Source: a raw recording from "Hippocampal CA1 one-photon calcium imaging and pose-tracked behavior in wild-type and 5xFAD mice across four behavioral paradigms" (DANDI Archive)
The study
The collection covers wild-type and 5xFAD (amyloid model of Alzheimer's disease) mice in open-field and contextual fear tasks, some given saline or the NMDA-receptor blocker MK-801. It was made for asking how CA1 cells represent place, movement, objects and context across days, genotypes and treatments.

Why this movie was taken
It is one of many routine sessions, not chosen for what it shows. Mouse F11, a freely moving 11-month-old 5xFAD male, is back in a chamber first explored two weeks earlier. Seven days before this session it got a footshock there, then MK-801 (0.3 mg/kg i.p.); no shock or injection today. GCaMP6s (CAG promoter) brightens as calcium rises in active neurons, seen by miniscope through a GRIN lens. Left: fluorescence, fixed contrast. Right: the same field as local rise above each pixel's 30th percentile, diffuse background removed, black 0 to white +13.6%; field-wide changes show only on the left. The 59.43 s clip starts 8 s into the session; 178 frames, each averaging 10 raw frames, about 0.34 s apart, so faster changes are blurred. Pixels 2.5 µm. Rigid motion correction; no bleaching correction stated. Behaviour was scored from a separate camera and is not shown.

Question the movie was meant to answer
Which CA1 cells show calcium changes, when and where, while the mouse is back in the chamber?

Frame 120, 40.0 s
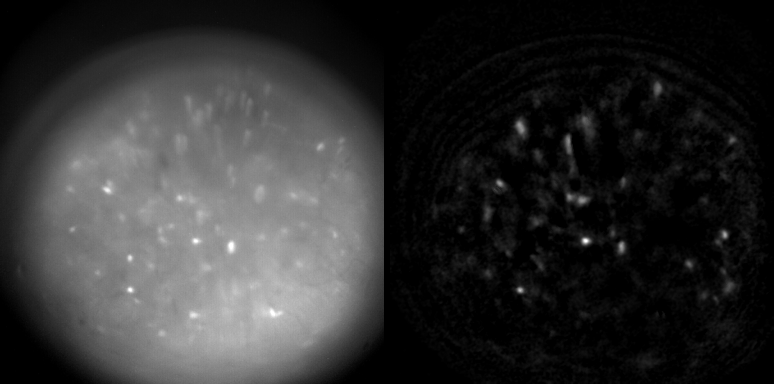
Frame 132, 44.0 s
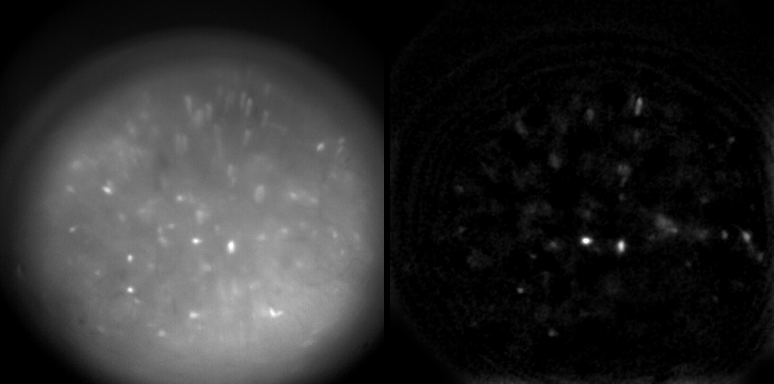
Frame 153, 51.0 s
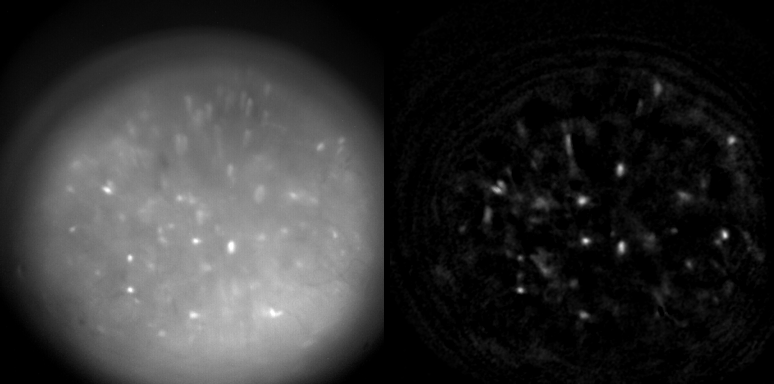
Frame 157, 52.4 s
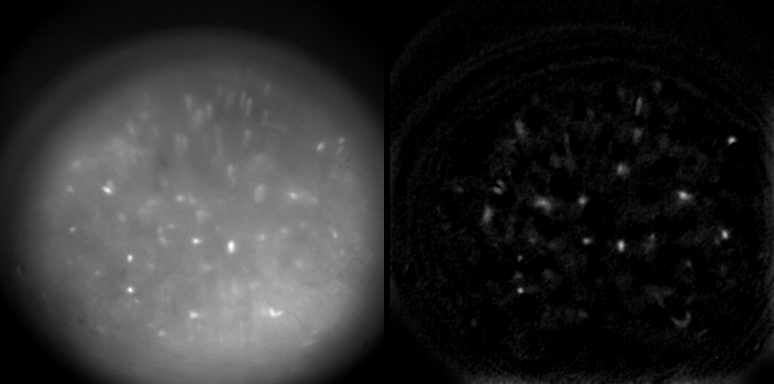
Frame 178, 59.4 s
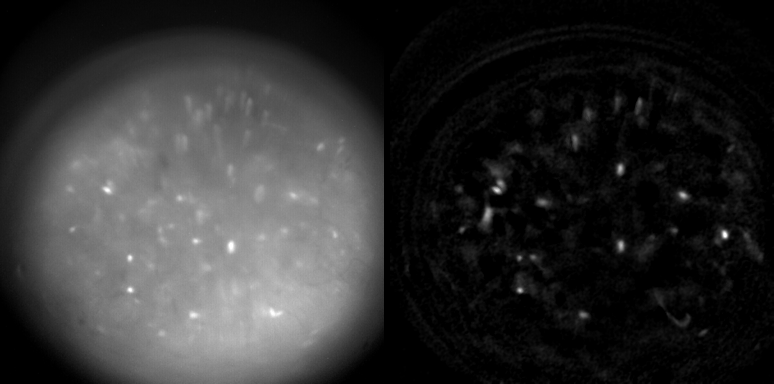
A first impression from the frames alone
Repeated soma-plus-branch events, after a long period of bright soma without a lasting network. Seen: the leftmost soma is bright for most of the first ~25 s with no lasting branched signal, then goes quiet. It later fires at about 41.0, 50.0 and 57.1 s, each time with a feathery network that fans toward the centre and fades before the soma. At 57.4 s a tapered process leaves the soma toward the network. Established: bursts and dendritic spikes can carry calcium into CA1 dendrites, and thin compartments clear faster. Inference: this cell may change from steady firing with little dendritic calcium to intense bursts or plateau events during a mostly frozen period. Dendritic plateaus are linked to rapid retuning in CA1, but nothing here shows retuning. Seeing a whole arbor by one-photon miniscope is unusual. Alternatives are co-active neuropil around the cell, or the raised background at 41.3 and 51 s; the 57.1 s event during freezing is the least confounded.

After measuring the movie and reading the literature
A CA1 cell's branches light with strong bursts
When one hippocampal neuron's cell body brightened most strongly, the same faint branched shape beside it, probably its own dendrites, lit up too; this was also seen two weeks earlier in the moving mouse, so nothing shows a special state of the fear test, and most smaller brightenings showed no branches.

What stands against the idea first. Only 9 of the 20 largest brightenings of this soma, in two movies, light its branch map. Full-rate and voltage tests of mechanism, and depth imaging of continuity, could not be run. Everything below concerns one cell in one mouse.

The branched events are real: 3 of 3 named events, about 41.0, 50.0 and 57.1 s, show a trunk with branches between the soma and the field's centre. A mask from the 57 s event picks out the other two above all 147 other onset frames; the 41 s mask predicts 57 s well but 50 s weakly. Turned about the soma, the common mask is strongest at its true angle in all three.

The contrast between early and late fails. At about 14.8 s, outside freezing, a soma rise lights the same map. The soma clips early. The 'leftmost soma' is two cells; the branches go with the lower.

The same mouse, exploring the chamber two weeks earlier, has the same soma. The mask lights at 3 of its 10 largest rises there, including the two largest, and not in the freezing bout; chance is 7 of 123 frames. The other seven show none detectable. One frame shows the reverse, branch signal with hardly any soma rise. So the branches go with the strongest somatic rises and are not shown to depend on freezing, fear memory or a late change of firing mode.

Neuropil is the main rival. The level of branch signal also follows local background, and the 41 s event rides on an 18% background rise and another active cell. But onset by onset, soma and branches stay correlated with background held constant (0.75 and 0.71), and 0 of 12 background-only rises light the map.

Could the data handling make it? Averaging ten raw frames hides order and blurs timing but cannot draw a recurring branch. One-photon light does project depths onto one plane, so branches of other cells may be included, notably at 41 s. Background subtraction could exaggerate the quick fading, and 59 s excerpts limit the counts.

Best account, inferred: the cell's own dendrites filling during strong firing and clearing faster than the soma. Bursts, dendritic spikes or plateaus, and pyramidal cell or interneuron, are not told apart. The nearest paper opened, two-photon imaging of CA1 interneuron dendrites, already reports spreading dendritic signals tied to the soma and somatic events without them. What is left as new is recognising one probable arbor by one-photon miniscope in two sessions. The dataset record does not mention dendrites.

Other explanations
1. A change to burst/plateau firing in the mostly frozen period (~0.05 as shown here). For: 50.0 and 57.1 s lie in freezing (41.0 s is 0.2 s before a bout); the 41 s event has more arbor per soma rise (0.23) than other large ones. Against: 14.8 s is outside freezing; earlier-session events at 1.3, 20.8 and 32.6 s are outside its only freezing bout of 1 s or more, in bins with motion index 241, 344, 365. Arbor per core rise is 0.13 at 57.1 s and 0.14 at 50.0 s, 0.13, 0.11 and 0.11 for the earlier-session hits, so no late excess except at 41 s, which is mixed with another cell and background. Clipped soma limits this comparison (14.8 s: 0.60, not interpretable).
2. Co-active neuropil or other cells as main source (~0.13; surely contributes at 41 s). For: background correlations and the misses above. Against: partial correlations, 0 of 12 background-only rises, angle specificity.
3. Motion or processing (~0.02): shifts at most 0.12 px; maps remade from the left panel.
4. Sustained-firing-spares-dendrites versus simple scaling: not separable. Arbor per core rise is 0.02-0.09 for the seven earlier-session misses, 0.11-0.13 for hits; that could be a threshold or noise.
5. Plateau versus burst backpropagation: not testable at 0.34 s without voltage.

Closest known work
Nearest: PMC6428725 (opened), two-photon soma and dendrite imaging of CA1 oriens/alveus interneurons in awake head-fixed mice: spreading dendritic transients tied to somatic ones, and some somatic events that do not invade dendrites. Same: both findings resemble this cell, including misses. Differs: two-photon, identified interneurons, head-fixed, and dendrite-soma correlation lost in immobility. PMC13475495 (opened): CA3 dendrites generally synchronous with soma, putative plateaus; other area. PMC6821494 (opened): most cortical dendritic transients coincide with global events, decay differing from soma. PMC6338468 (opened): freely moving one-photon endoscopy, neuropil attributed to backpropagating spikes, only bursts visible; striatum, collective signal. PMC12483510 (opened): large CA1 somatic transients often do not form place fields, and somatic imaging cannot confirm dendritic plateaus. PMC12318034 (abstract only): head-mounted two-photon dendrites. Left as new: one probable CA1 arbor recognised in two sessions by one-photon miniscope in a moving mouse; I found no such case, but searches were few.

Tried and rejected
Whole-region map correlation: background-rise frames also reach 0.61; replaced by flank-subtracted masks and rotation. Faint branch at frames 59-61 as an early arbor: map does not match (r -0.12, 0.28, 0.07). Level regression: does not separate cell from neuropil. Automated arbor screen: target only sixth of 11 in its own movie, top scores elsewhere vessel-like or background; not used. 'Whenever the soma brightens' (my first wording): rejected, 11 of 20 largest rises miss. The motion index first given for 32.6 s in the earlier session (262) was a misreading; it is 365.

